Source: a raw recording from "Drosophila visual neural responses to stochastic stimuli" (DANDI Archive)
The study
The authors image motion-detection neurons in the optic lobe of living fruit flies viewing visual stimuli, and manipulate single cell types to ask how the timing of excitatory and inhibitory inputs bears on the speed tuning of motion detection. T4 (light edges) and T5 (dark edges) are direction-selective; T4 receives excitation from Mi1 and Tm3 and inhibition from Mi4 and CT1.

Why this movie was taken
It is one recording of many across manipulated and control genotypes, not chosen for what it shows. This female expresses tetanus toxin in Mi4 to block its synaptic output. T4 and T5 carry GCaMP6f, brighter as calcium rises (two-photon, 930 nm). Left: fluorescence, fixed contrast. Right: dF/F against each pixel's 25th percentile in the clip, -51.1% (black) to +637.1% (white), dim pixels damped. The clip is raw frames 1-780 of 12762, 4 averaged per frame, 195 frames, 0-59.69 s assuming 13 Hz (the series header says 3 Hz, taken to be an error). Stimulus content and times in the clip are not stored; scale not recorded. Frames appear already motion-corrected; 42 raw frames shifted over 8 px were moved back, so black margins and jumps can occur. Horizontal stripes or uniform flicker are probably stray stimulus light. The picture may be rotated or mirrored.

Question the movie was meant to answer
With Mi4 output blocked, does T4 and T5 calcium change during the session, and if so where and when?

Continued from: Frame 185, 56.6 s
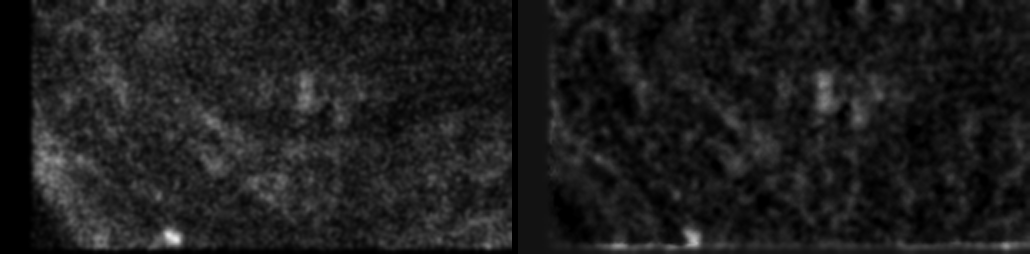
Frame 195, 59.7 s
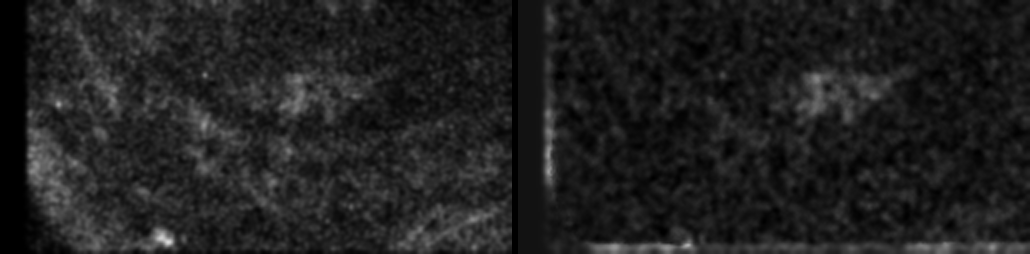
The small interior group of T4 or T5 processes stays active to the end of the clip, with calcium that probably waxes and wanes rather than decaying once. Its spots fade to a trace at 57.5 s, return brighter by 58.2 s with a new flanking spot, then spread into a diffuse wedge by 59.7 s. The group keeps its place relative to the border spot, so it is the same site, raised for about 4 s, which suggests repeated or sustained excitation.

The brain is displaced furthest at 57.5 s, so motion may deepen that dip. Position is similar at 57.2 and 58.2 s, which favours a real rise, but a neurite across the neuropil also brightens, so depth may contribute. The final haze could be neighbours joining or lost focus.

Four of five other flies viewed, two genetic controls among them, also become active between 57 and 60 s, and one control's stray-light background rises then. A light edge entering the scene probably drives at least part of this response. With Mi4 silenced, activity in this minute is local and comes in bouts separated by quiet, much as in the controls.

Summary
T4 and T5 compute local motion direction from columnar inputs. Tetanus toxin in Mi4 should remove one inhibitory input to the base of the T4 dendrite, leaving CT1 and C3 (PMC6338461). GCaMP6f reports calcium in both types together.

Most of the neuropil stayed near baseline, with calcium rising in small groups of processes. An interior patch was active intermittently from about 0.3 to 10.2 s. From 11.1 to 12.6 s, activity advanced from the edge of the imaged field to a third interior site, which reached the display limit, and on along a beaded band; a group across the neuropil lasted until about 14 s. A much weaker wave followed the same line in the same direction from 23.4 to 24.6 s. From 34.5 to 36.6 s, activity crossed the other way, from the far side to the site that surged first at 11.1 s. A far-side process was raised from 38.8 to about 44 s. Small responses followed at 48.0 to 52.6 s, and an interior group was active from about 55.4 to 59.7 s. Brain movement and depth changes probably reshaped several of these events.

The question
The movie answers this partly. T4 or T5 calcium does change with Mi4 output blocked: locally, in bouts and at changing sites. The clearest evidence is the edge surge at 11.1 s, the cluster at 12.0 s, the two sites at 35.1 s and the far-side climb from 39.7 to 41.2 s. The quiet from 15 to 23 s and from 25 to 31 s shows no lasting overactivity. The strips at the field's edge are displacement.

Much of this activity is probably evoked. Five other flies, two genetic controls among them, are active near 12, 24 and 34 s, and stray light in one control suggests that the screen brightened near 8 to 13 and 33 to 37 s and darkened near 21 to 26 and 46 to 51 s. The clip covers only the first minute of about 16. It cannot separate T4 from T5, and the waves themselves show no Mi4 effect, since controls have them too.

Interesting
1. Activity crossed the same columns one way near 12 and 24 s and the opposite way near 35 s. Both controls also reverse between 24 and 34 s. Edges moving in opposite directions would explain it. I am fairly confident in the order and moderately confident in the cause. The stimulus log and receptive-field mapping would test it.

2. The far-side process stayed raised for about 5 s after the second wave, when the screen was probably steadily bright. All three Mi4-silenced flies viewed held local activity from 38 to 44 s; two controls and a Mi1-altered fly held none. Lost inhibition could prolong T4 responses; in another study, blocking GABAergic C2 or C3 let T4 respond strongly to full-field flashes (PMC13211874). This is only a lead: six flies, different fields, and no such activity here from 15 to 21 s. Matched fields in more control and Mi4-silenced flies, with T4-only and T5-only drivers, would test it.

3. Responses near 24 and 48 s, when the scene was probably darkening, were much weaker here than those near 12 and 35 s. The processes in view may be mostly T4, or the planes may have differed. I have little confidence in either. Light and dark edges shown separately, with a calcium-insensitive marker to track depth, would decide.

